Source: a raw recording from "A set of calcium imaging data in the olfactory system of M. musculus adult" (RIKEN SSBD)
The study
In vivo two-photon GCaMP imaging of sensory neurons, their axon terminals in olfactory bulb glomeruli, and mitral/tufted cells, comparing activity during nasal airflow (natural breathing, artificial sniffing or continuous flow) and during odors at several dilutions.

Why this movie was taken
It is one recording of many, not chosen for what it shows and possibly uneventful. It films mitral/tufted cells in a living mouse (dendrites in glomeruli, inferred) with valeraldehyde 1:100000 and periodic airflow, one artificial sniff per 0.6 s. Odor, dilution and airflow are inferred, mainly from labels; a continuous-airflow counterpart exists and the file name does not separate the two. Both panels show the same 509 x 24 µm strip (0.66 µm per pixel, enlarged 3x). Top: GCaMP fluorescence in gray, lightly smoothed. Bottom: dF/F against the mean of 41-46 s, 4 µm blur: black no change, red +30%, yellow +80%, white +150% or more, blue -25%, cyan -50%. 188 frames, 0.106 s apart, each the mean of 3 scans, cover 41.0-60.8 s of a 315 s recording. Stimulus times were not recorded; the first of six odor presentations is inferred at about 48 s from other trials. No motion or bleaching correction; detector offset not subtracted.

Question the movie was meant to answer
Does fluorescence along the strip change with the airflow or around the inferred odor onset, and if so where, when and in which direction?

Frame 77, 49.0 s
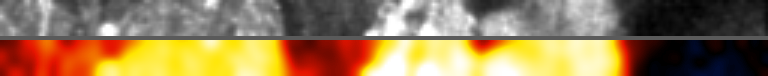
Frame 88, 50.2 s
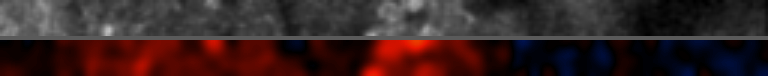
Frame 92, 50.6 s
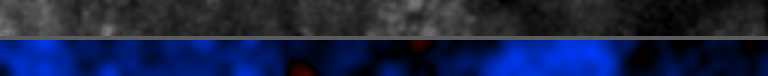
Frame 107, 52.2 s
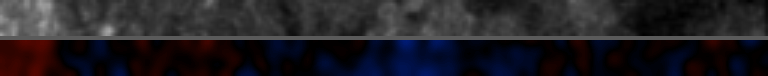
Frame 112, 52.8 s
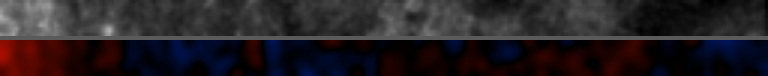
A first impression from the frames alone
The unit that responds first to odor also stops first and then goes below baseline with weakened airflow drive. Frames and notes: this unit starts first (48.9 s) and crests about 0.1 s before the others in the second burst. It holds much less calcium between and after the bursts (49.5 and 50.0 s). It is back at its mean by 50.2 s, then falls about 20% below behind a sharp border. Its cycle average is about 17, 13 and 10% low over three sniffs, with its swing cut from about 23% to 7%. Inference: early onset, fast termination and undershoot may be one linked property, such as strong intraglomerular inhibition, presynaptic inhibition of its sensory axons, receptor adaptation, or an intrinsic pause. The reduced response to airflow suggests that input or gain is lowered, not only that calcium has cleared. Established elsewhere: suppressed mitral/tufted calcium usually accompanies reduced glutamate signals (PMC8059884).

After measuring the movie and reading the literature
First unit to respond dips after odor
In a mouse's smell centre, the unit that reacted first to a faint odor also switched off first among three responsive units and fell below its resting level for one to two seconds, and in the recording with artificial sniffs it briefly responded only weakly to air.

The needed tests cannot be run here: the other five presentations, axon or glutamate signals, a calcium-insensitive reference and drugs are absent. One test came out against the claim: in the continuous-airflow movie the central unit dips as deeply as the right one (-7.7 and -7.3 points).

Three strongly odor-driven units, probably glomeruli filled with mitral/tufted dendrites, lie along the strip. Before odor each brightens with every artificial sniff. At the first odor presentation all three fire two bursts. The right-hand unit rises first in 2 of 2 movies, by 44 and 74 ms over the central unit. Both leads are below one frame but stable across its pixels. It also returns to baseline first of the three in both.

It then falls below its resting level in 2 of 2 movies, by 12 and 7 points over three sniffs, with recovery constants of 1.8 and 0.8 s. In the sniffed movie the dip is clearly deeper than in its neighbours and stops at the unit's border. There, its response to each sniff falls from 23 to 10%, outside its own no-odor range. This is more than a lowered baseline: adding an artificial dip to quiet data leaves the swing unchanged, while halving the swing is detected. Swing is back by the fourth sniff, before the level. Airflow has not stopped, since the left edge still swings by 30%. Left and central swings also fall by about 30%, but their late no-odor windows reach the same values.

Several measurements limit this. Central and left saturate the color scale at the main crests, so peak sizes and the valley between bursts are unreliable. The right unit's texture changes during the dip in both movies and central shifts by a quarter pixel in the main one, leaving a small focus effect possible. Scan averaging and blur limit timing but would not make a dip confined to one unit.

The first reader's linked property is therefore not established. Onset goes with dip across bins (rho 0.90 and 0.83), but so do pre-odor swing and, in the continuous movie, response size, and only three or four units are independent.

The best reading is a real, brief fall in net drive after odor excitation. Adaptation is my preferred cause and lasting inhibition the main rival; neither was tested. Post-odor inversion in mouse glomeruli is known (PMC13066794), and suppressed output calcium usually accompanies reduced glutamate (PMC8059884). What remains as new is the halved airflow response in one unit, once. The probable source paper could not be read.

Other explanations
1. Inhibition outlasting the odor (within the glomerulus or lateral), about 25%. For: lasts 1-2 s; swing returns before level. Against presynaptic GABA-B as main cause: suppressive responses survived its block (PMC8578712), though those were not post-excitation dips. GABA-A routes untested.

2. Onset order, early stop and undershoot are one linked property (first reader), about 15%; not exclusive of the others. For: order and dip occur together in the right unit in 2 of 2 movies; bin correlations of onset with dip 0.90 and 0.83. Against: neighbouring bins are not independent (three or four units); central dips as much as right in the continuous movie despite starting 74 ms later; the edge in main stops first without early half-rise; dip also correlates with response size (continuous) and with pre-odor swing (rho -0.57 and -0.65); onset does not predict swing ratio in the continuous movie (rho 0.20, where swing is noise). Aligning on each unit's return leaves central -5.8 and left -2.1 in main, so leftover odor calcium does not hide an equal dip there.

3. Focus or tissue movement, about 10%. For: texture falls in both movies; 0.25 px shift in central. Against: no shift in the right unit beyond control, dim flank steady, recurrence after odor. Dimming alone would leave 0.86 of the swing in color data, or about 0.66 in the gray panel with its larger offset removal; 0.44 and 0.43 were seen.

4. Field-wide decline after 46 s, rejected for the right unit by local baseline (-12.1); central and left in main are not clearly outside late decline.

5. Airflow stopping, rejected: edge swing 30%.

6. Indicator or bleaching effect, about 5%.

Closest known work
Nearest: PMC13066794 (opened passages): mouse mitral/tufted glomerular dendrites, ON and OFF responses anticorrelated after odor, an inverted afterimage over seconds. Same: odor-excited glomeruli tend to fall after offset. Differs: awake mice, 5 s odors. Left as new: one unit's sniff-locked airflow response cut to less than half during the dip, in one presentation; not found in the passages read.

PMC8059884 (opened passages): mitral/tufted suppression usually accompanies reduced glutamate. PMC8578712 (opened passages): suppression survives GABA-B block. PMC6397951 (opened passages): onset latency set by glomerulus over about 150 ms, diverse offsets; juxtaglomerular cells, no undershoot link found. PMC13116878 (opened passages): basal glomerular activity partly airflow-driven. PMC6597857 (opened passages): sniff-linked suppression rare, also with clean air. PMC3610170 (opened passages): habituating sniff-by-sniff glomerular responses during odor. PMC4585128 (abstract only): habituation after 30 s odor, attributed in its title to reduced peripheral input.

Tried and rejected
Run at review: swing in the gray panel and with a cubic trend (right 9.7%), dip-only injection with a halved-swing positive control, own-return alignment, pixel-block resampling of onset, clipping per unit. Withdrawn from my first draft: that the right unit dips deepest in general; that slow neighbours hide an equal dip in main; that left and central clearly lose swing; that peak size is unrelated to the dip; that clipping is negligible (3% was the whole-frame figure); that dip and swing recover together. Adding odor texture did not restore the right-unit texture correlation (0.91 to 0.92). PROCESSING: each frame averages 3 scans and the map is blurred 4 um; this limits onset timing and softens borders but cannot create a dip confined to one unit or halve its swing alone. Fixed baseline, unsubtracted offset and color ceiling change amounts. The excerpt leaves one presentation per movie.

